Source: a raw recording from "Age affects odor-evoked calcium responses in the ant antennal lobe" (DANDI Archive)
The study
The authors use volumetric two-photon calcium imaging of the antennal lobe in living clonal raider ants (Ooceraea biroi) to ask whether odour coding differs between young, nurse-like ants (about two weeks old) and older, forager-like ants (about two months old). Ants received five general odorants or two alarm pheromones at 3% or 48% in paraffin oil, or the solvent alone.

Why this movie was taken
It is one of many recordings in that collection, not chosen for what it shows. A 20-day-old worker (clonal line B; ie1-DsRed, ObirOrco-QF2, 15xQUAS-GCaMP6s) receives 48% 3-hexanone, a general odorant, triggered from 2.4 to 7.4 s. GCaMP6s reports calcium in Orco-positive olfactory sensory axons in the glomeruli. Right antennal lobe; up is lateral, right is anterior. Top row: mean of 4 planes 25-70 µm deep; bottom: mean of 4 planes 85-130 µm deep. Left: fluorescence, with separate contrast per row. Right: dF/F against the first 3 volumes (dark grey no change, brighter a rise, black a fall). 40 volumes, 1.21 s apart, 0-47.18 s; 0.385 µm per pixel. Only 8 of 33 planes are used, so other glomeruli are missed. Planes are aligned in x and y only; depth shifts can cause flicker or mottling, and bleaching slow dimming.

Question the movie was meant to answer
Does calcium in the sensory axons change around the odour period, and if so where, when and in which direction?

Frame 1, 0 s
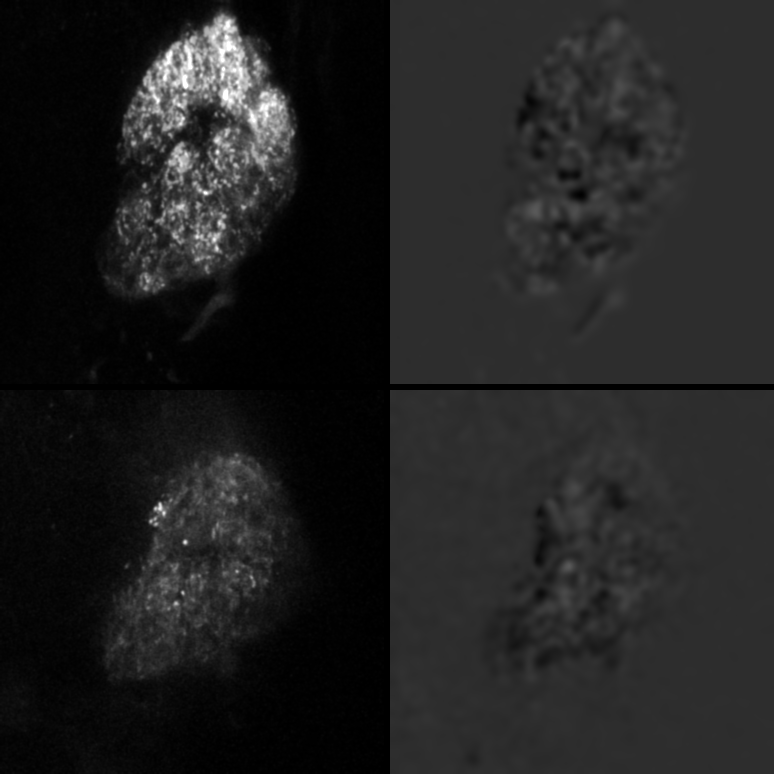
The olfactory sensory axons are at rest here, about 2.4 s before the odour trigger. Each axon runs from a neuron in the antenna into the antennal lobe and ends in a glomerulus, where it synapses onto projection neurons and local interneurons. In insects generally, neurons expressing the same receptor converge on the same glomerulus, so an odour becomes a spatial pattern of active glomeruli; ants have hundreds of them. Odorant opens receptor–Orco channels, the neuron spikes, and calcium enters its terminals, where GCaMP6s brightens. The signal is therefore sensory input, not the output of the lobe.

Resting GCaMP6s already outlines the superficial glomeruli as packed, grainy clusters of terminals, around a dark core that probably holds few labelled axons. The deeper terminals look dimmer and less distinct, which may partly reflect light scattering, and the separate contrast prevents comparing calcium between depths. Patchy brightness mixes axon density, indicator level and resting calcium, so it does not mean some glomeruli are active.

The dF/F maps show only fine, mixed rises and falls, with no whole glomerulus standing out, as expected for a volume that belongs to its own baseline. 3-Hexanone will test which glomeruli receive input, and whether calcium rises or falls there.

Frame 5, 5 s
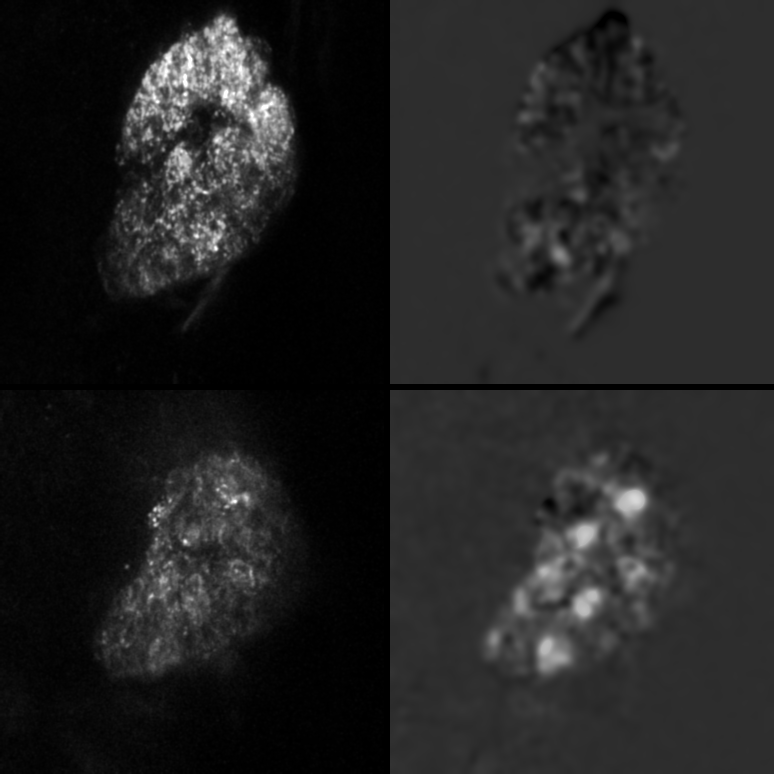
The sensory axons are now delivering odour-evoked input to a subset of deep glomeruli. At about 3.6 s, just over a second after the trigger, the deep terminals showed at most a faint rise near the lateral-anterior edge; one volume later, several compact, glomerulus-sized patches have risen strongly, scattered from there to the medial edge, with weaker patches between them. Probably 3-hexanone has reached the antenna, its receptor–Orco channels have depolarised particular neuron types, and their spikes have opened calcium channels in the terminals. Odour travel and GCaMP6s kinetics could both contribute to the delay. At this high concentration, less sensitive receptors may be recruited too.

The superficial terminals show mainly mixed, grainy changes, with one small medial rise that is not yet convincing. The lateral tip's fall accompanies a change in the strand beside the lobe, so a depth shift is likelier than inhibition. Such a shift might also sharpen some deep patches, but hardly explains so many compact rises with so few matching falls.

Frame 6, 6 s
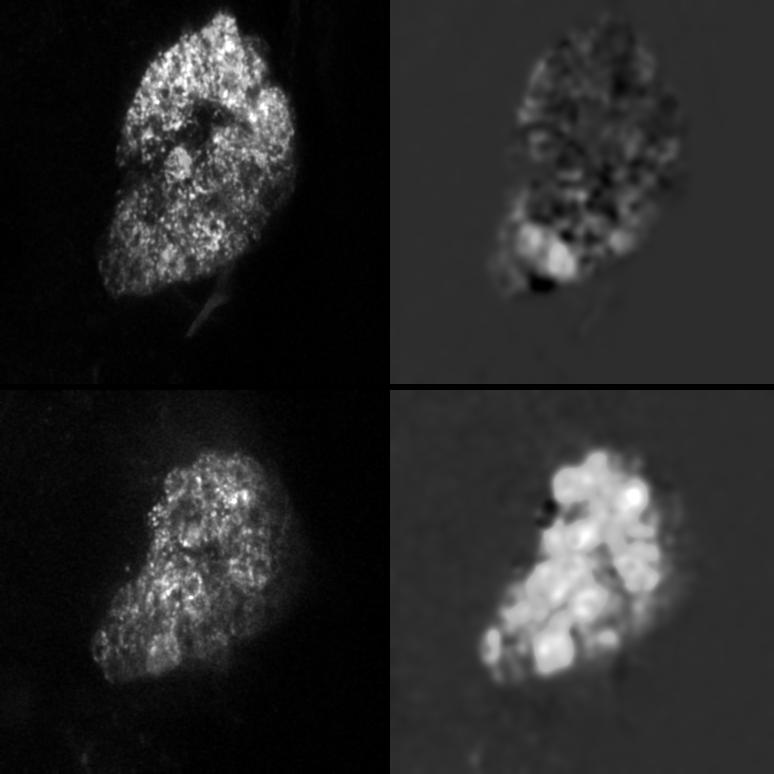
Sensory input has spread from a few deep glomeruli to most of the deep lobe within one volume, while the odour is still being triggered. The patches that led at 5 s remain among the strongest, and terminals between them have now risen too, joining into a nearly continuous field that leaves small gaps and a weak anterior-medial margin. Odour concentration at the antenna is probably still climbing and recruiting less sensitive receptor types, while calcium and GCaMP6s signal build up in each terminal. Scatter and plane averaging may merge neighbouring glomeruli, so the number responding is uncertain.

A posterior-medial cluster of superficial terminals has now clearly risen, making the small rise at 5 s convincing, while most of the superficial lobe stays mixed. The lateral tip's fall has gone, supporting a transient depth shift. The dark spots beside the medial cluster and at the deep posterior edge may also be displacement, so neither is good evidence of inhibition.

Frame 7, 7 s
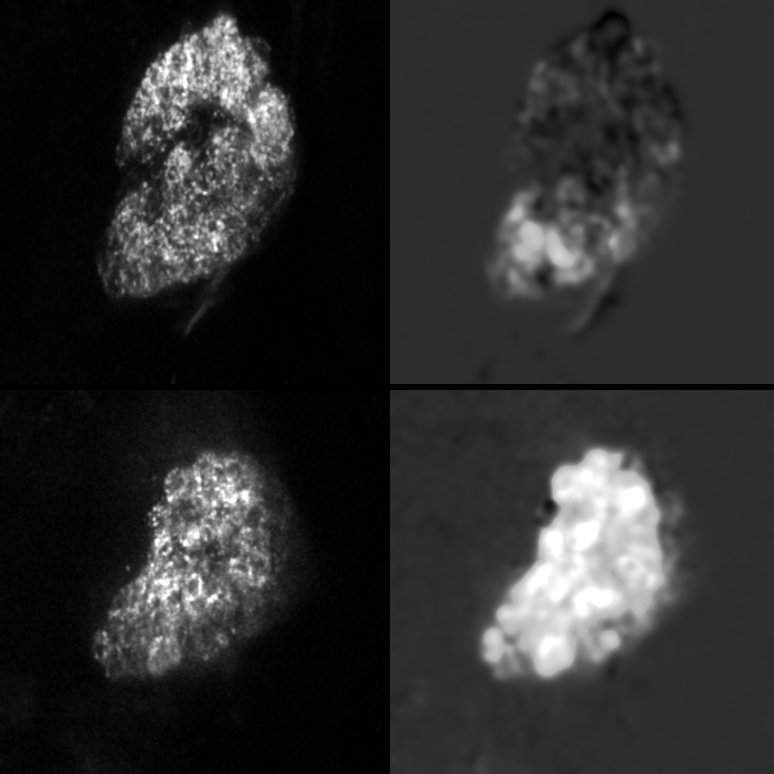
Odour-evoked calcium is still building in the sensory axons, just before the trigger ends. The deep terminals that responded by 6 s have risen further and the gaps between them have largely filled, so the new signal comes mostly from strengthening and later-joining terminals within the same region. The anterior-medial margin still lags, although one small patch there persists. Probably the receptor neurons are still firing, and calcium enters faster than pumps clear it; slow GCaMP6s kinetics would add to the build-up. The strongest patches approach the top of the display, so their ranking is now unreliable.

The superficial response has grown around the posterior-medial cluster, with weaker rises reaching posteriorly and anteriorly, while the lateral superficial glomeruli show no coherent rise. This regional difference argues against a uniform brightness change and suggests that 3-hexanone activates receptor types unevenly across the lobe. The dark ring at the lateral tip appears as the neighbouring strand changes too, so displacement is likelier than inhibition. The dark medial spot has shrunk and shifted, also favouring movement.

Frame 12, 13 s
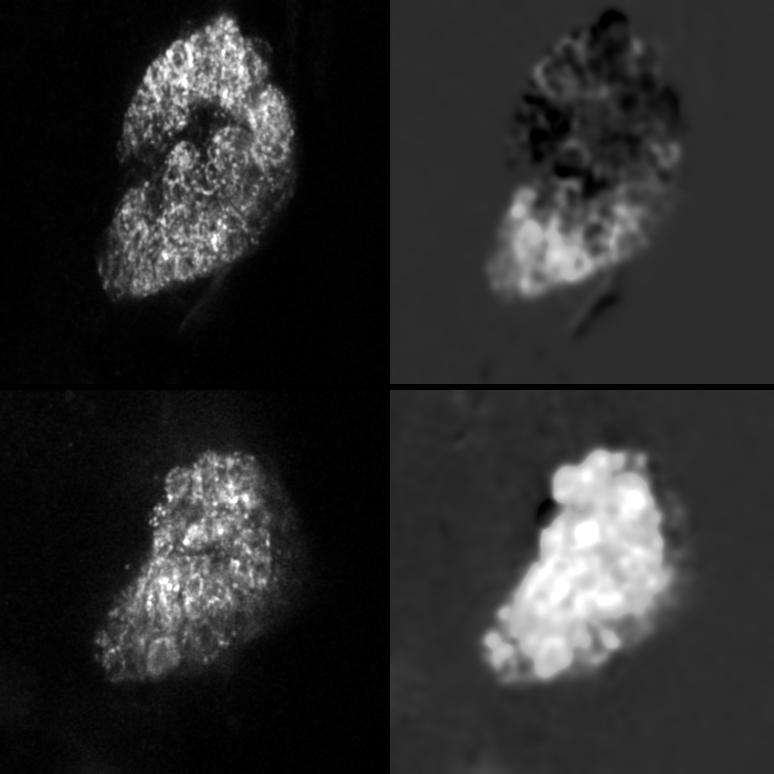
The sensory axons stay loaded with calcium more than five seconds after the trigger ended, but have begun to lose it. Deep terminals peak at about 10 to 11 s, when their mean fluorescence is nearly three times baseline; by 13 s nearly a quarter of that excess has gone, with gaps reopening first at the medial end, while the strongest patches remain near the display limit. GCaMP6s usually decays within a few seconds, so a peak after the trigger and so slow a decline probably reflect a lasting calcium source. Receptors may keep firing because odour lingers in the airstream or on the antenna. The terminals may also release stored calcium: in Drosophila receptor-neuron terminals, a 5 s odour adds a delayed component from internal stores [PMC3226658]. Nothing here separates these.

The superficial response remains posterior-medial. Its two leading patches have broadened and joined, the dark spot between them has filled in, and the anterior-medial rises hold as rims around darker centres.

New dark patches in posterior-lateral and central superficial glomeruli appear strongly at 10 s, nearly vanish at 11 s, and return by 13 s. That reversal is faster than expected for indicator decay and recovery, and the glomerular outlines change too, so depth shifts are likelier. Their repeated location leaves a real calcium fall possible but unproven.

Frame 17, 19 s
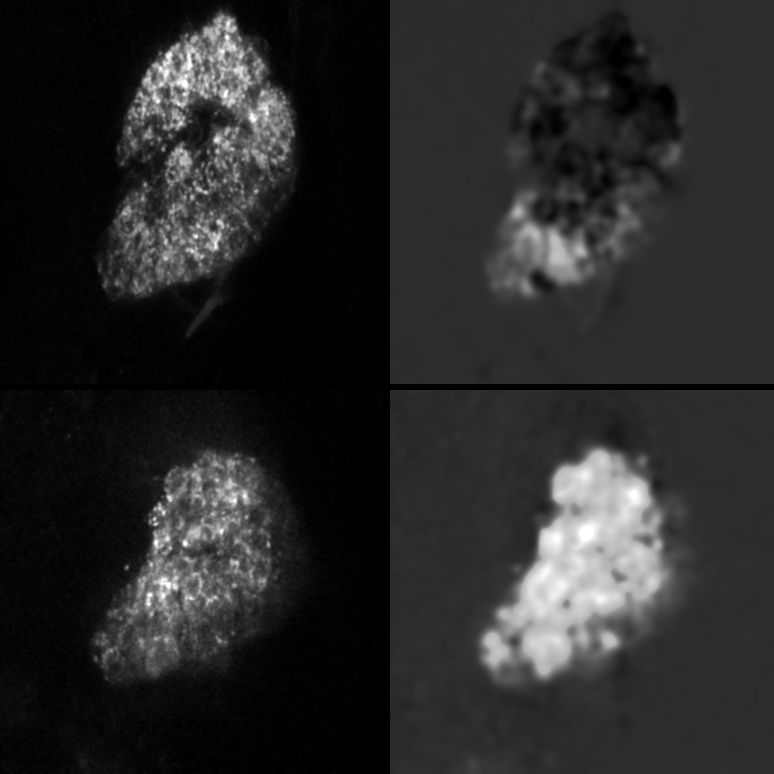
The sensory axons are now slowly clearing their calcium, though most deep terminals remain well above baseline almost 12 s after the trigger ended. Their signal eases gradually, and gaps reopen between glomeruli along the anterior side and medial end, while the strongest central patch persists longest. Probably calcium entry is waning as odour leaves the antenna, with pumps and exchangers starting to outpace it; terminals driven near threshold would drop out first. Lingering odour or release from internal stores could stretch the decline: in Drosophila, 5 s odour pulses kept calcium raised in these terminals for roughly 40 to 90 s, depending on the odour [PMC3226658].

The superficial posterior-medial response is weakening too, although its core persists. The sharp dark spot appearing within it at 18 s looks more like displacement.

Lateral superficial glomeruli now show a broader, sustained fall, strengthening anteriorly even as the neighbouring strand returns towards baseline, which makes displacement alone less convincing than before. Yet these glomeruli are only about a fifth dimmer at most, and in this ant's trial with an alarm pheromone, which evoked no comparable rise, the lateral region dimmed almost as much by this time. Bleaching or slow drift is therefore the simpler reading; receptor inhibition, or GABA release from local interneurons onto the terminals, remains possible without being needed.

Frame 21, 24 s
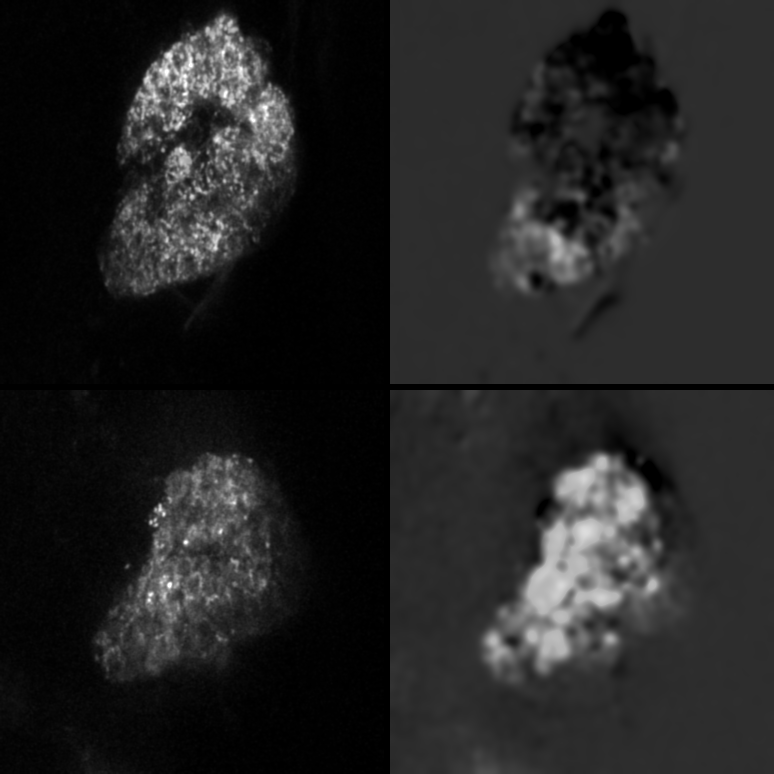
The sensory axons keep clearing calcium, with deep input now breaking up into separate glomeruli almost 17 s after the trigger ended. From 19 to 23 s the deep terminals dim gradually and gaps widen along the anterior side, while central and posterior patches hold on longest. Receptor types probably differ in how long fading odour keeps them firing, so their glomeruli drop out at different times.

The abrupt extra loss at 24 s is probably not all clearance: dark rims appear at the lateral-anterior and posterior edges of the deep lobe as its outline shifts, so tissue displacement likely exaggerates the step.

The superficial posterior-medial response is also waning, its core now uneven, with a dimmer area beside the remaining bright patch. The lateral superficial fall persists even at 22 s, when the neighbouring strand is nearly back to baseline, and deepens at the tip by 24 s. This persistence favours a lasting decrease over brief displacement, but bleaching or slow drift could produce it as well as inhibition.

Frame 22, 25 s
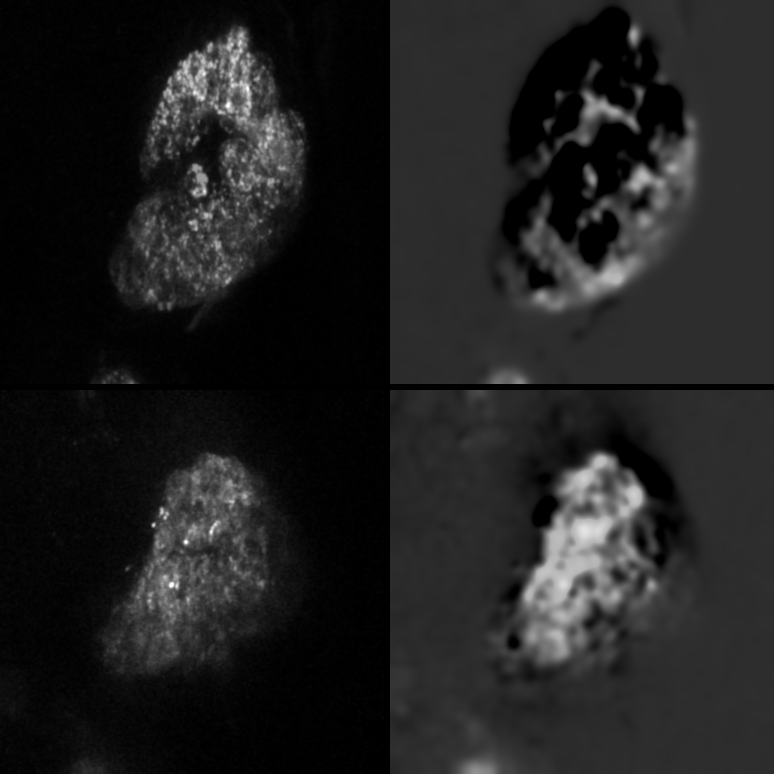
The antennal lobe itself has moved, and this step says little about calcium. In one volume, the superficial glomeruli shift about 8 µm anteriorly and medially, their dark core opens wider, and a grainy, labelled structure appears beyond the medial side, perhaps part of the opposite lobe. Their fine pattern fits the earlier one poorly even if this shift is undone, so the tissue has also changed depth or tilted. A contraction of muscle in the head or gut of this living ant probably pushed the brain. The deep lobe's outline stays almost in place although its bright specks rearrange. Because each plane was aligned separately, that does not show the deep tissue stayed still: alignment may have corrected its sideways movement and failed for the superficial planes.

The sharp superficial falls across the lateral and central lobe, and the rises along the anterior-medial margin, follow this displacement. They are not good evidence of inhibition or new odour input, and the posterior-medial response can no longer be separated from them. The deepening at the lateral tip at 24 s may have been the start of this movement.

A central deep band stays well above baseline, so some odour-evoked calcium probably remains in those terminals, but how much has cleared cannot be judged here.

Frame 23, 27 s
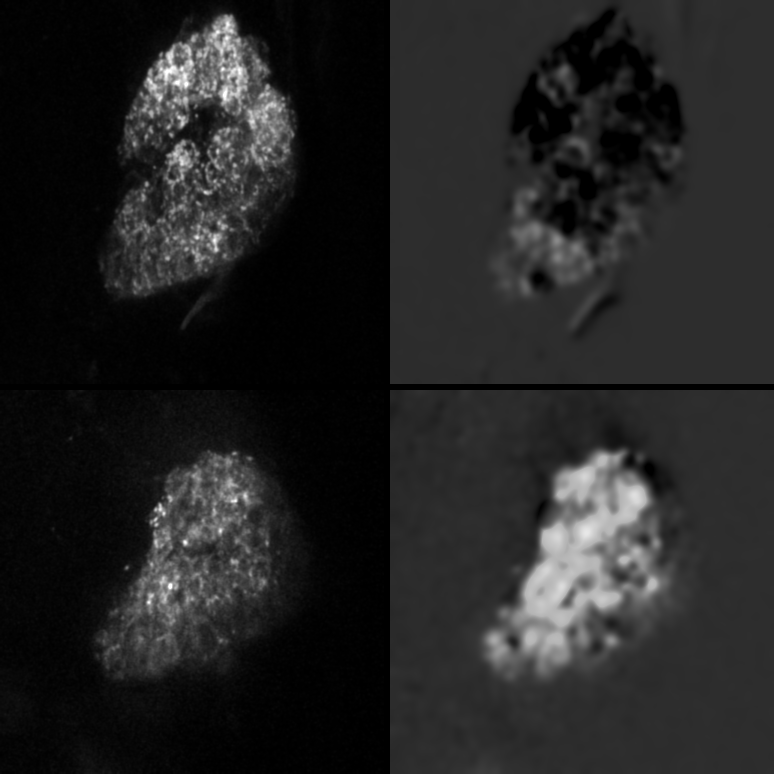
The antennal lobe has largely moved back within one volume, and the sensory axons still hold odour-evoked calcium about 19 s after the trigger ended. The superficial glomeruli resume roughly their earlier arrangement, and the labelled structure beyond the medial side is gone. The tissue has probably relaxed after a brief contraction. The strand's paired rise and fall shows that it is not yet fully back in place.

The superficial rises along the anterior-medial margin collapse with the return, too fast for ordinary clearance, which confirms displacement. The posterior-medial response re-emerges where it was before, weaker than at its height, so those terminals probably never emptied.

The deep terminals look fuller than at 25 s, with a nearly continuous central and posterior field. Recovered alignment explains this more simply than renewed firing, although a depth offset could also inflate it. The lateral and central superficial falls shrink into patches but persist; residual misalignment, bleaching or a true calcium decrease remain possible.

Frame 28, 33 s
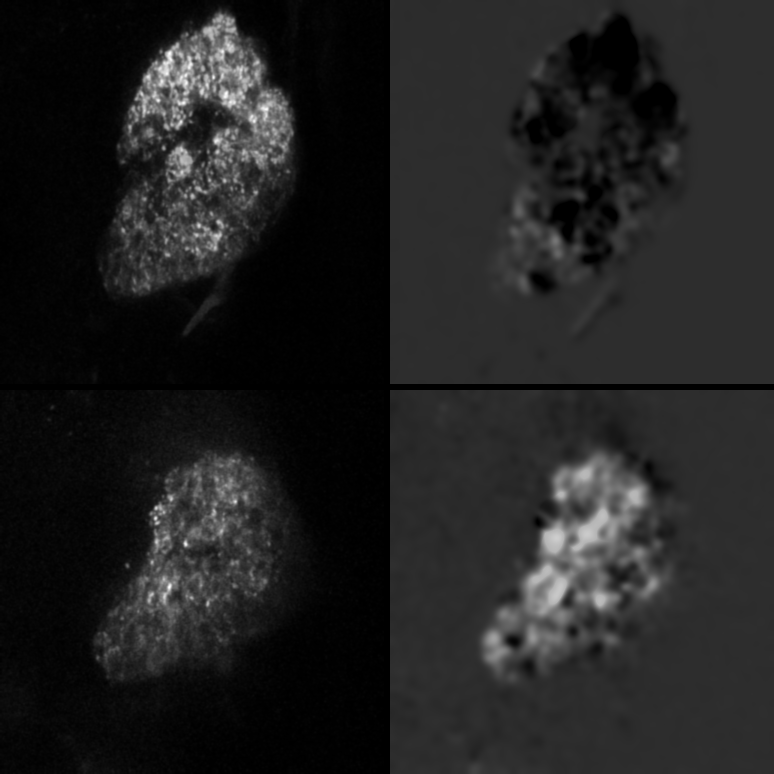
The sensory axons have resumed gradual calcium clearance, about 25 s after the trigger ended. Deep terminals lose only about a sixth of their remaining excess from 27 to 29 s, then dim volume by volume to roughly half their 27 s level by 33 s and separate into individual glomeruli. The medial end and anterior side weaken most and the lateral-anterior glomeruli lose about half, while a central patch and two posterior glomeruli stay strongest. Probably receptor firing or store release is fading at different rates, with pumps and exchangers removing the remaining calcium. The posteriormost of these glomeruli now shows a bright rim, perhaps because labelled terminals concentrate there, though small shifts could also draw such a ring.

The superficial posterior-medial response wanes to a faint remnant.

Superficial falls do not move together. Posterior-lateral patches ease by 29 s as the lobe settles, the lateral-anterior side stays low, and the tip, still a ring at 28 s, fills with a deeper fall from 29 s. A central-medial patch that had risen with the odour is now about a third below baseline. The easing and the ring are better explained by depth drift than by calcium, and slow bleaching fits the steady lateral level. Inhibition of the central-medial terminals is possible, but outlines near the core also change.

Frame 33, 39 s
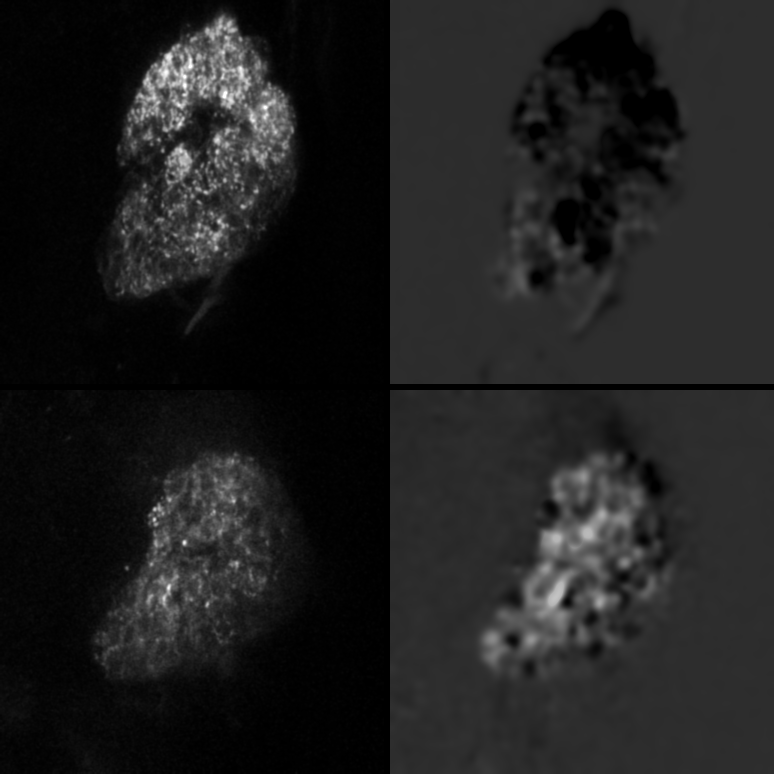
The sensory axons keep clearing calcium, and deep terminals as a whole fall from about 30% to 16% above baseline between 33 and 39 s, about 31 s after the trigger ended. The lateral-anterior glomeruli lose some 60% of what remained, but the central patch only about a third, without a clear change of pace in either. Receptor types or their terminals therefore shed calcium at different rates, as expected if firing has largely faded and pumps and exchangers are removing unequal loads. Bleaching may add to the dimming.

The rimmed posterior glomerulus narrows to a bright streak beside a dark spot, matching a bright fibre-like strand in the fluorescence. Displacement of labelled axons now explains this rim better than concentrated terminals.

The superficial posterior-medial response is barely distinguishable. Falls have merged across the lateral tip and anterior side; the tip's fall opens into a ring at 36 s and has largely filled again by 38 s, too quickly for bleaching. The neighbouring strand's paired rise and fall also returns, so movement contributes, although the broader fall could still include bleaching or inhibition.

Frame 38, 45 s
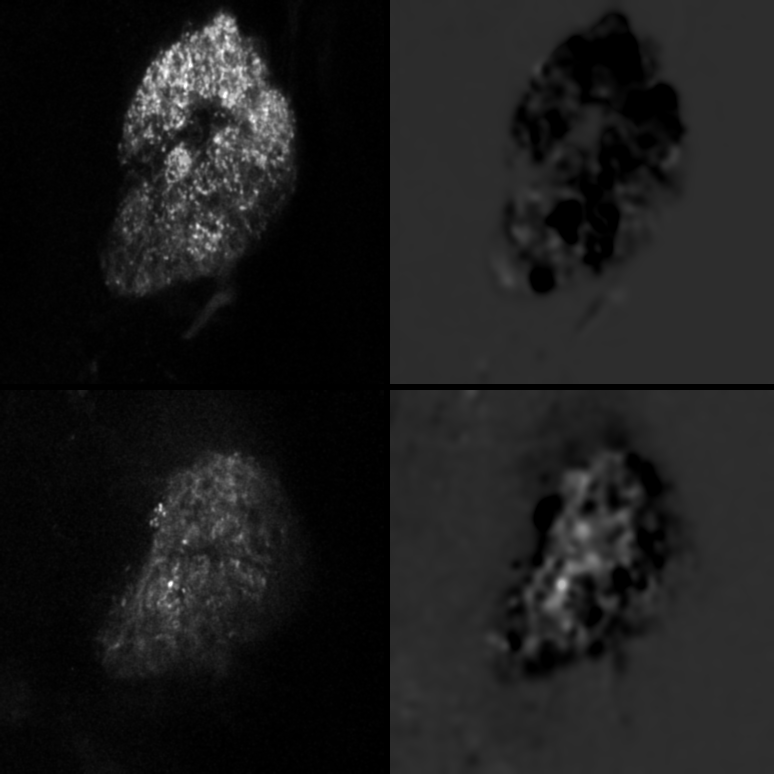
The sensory axons are nearing the end of their odour response, though some deep terminals still hold extra calcium about 37 s after the trigger ended. Deep input eases unevenly until 44 s. The medial end brightens briefly at 41 s and then fades again, too short-lived to count as renewed firing. Losses grow along the anterior and medial sides, while a central patch and a posterior streak persist. Most receptor firing has probably stopped, leaving slow calcium removal.

The larger drop at 45 s is not simply clearance. Dark rims widen around the deep lobe while its medial-posterior edge recedes and a dark cleft sharpens across it, so the tissue has probably moved again. The bright posterior speck follows a labelled strand and is weak evidence of persisting input.

Superficial falls now extend from the lateral tip through the central and medial glomeruli. Several medial dark patches hold their place across these volumes, so they are not just flicker, but slow drift, bleaching and lowered calcium remain inseparable.

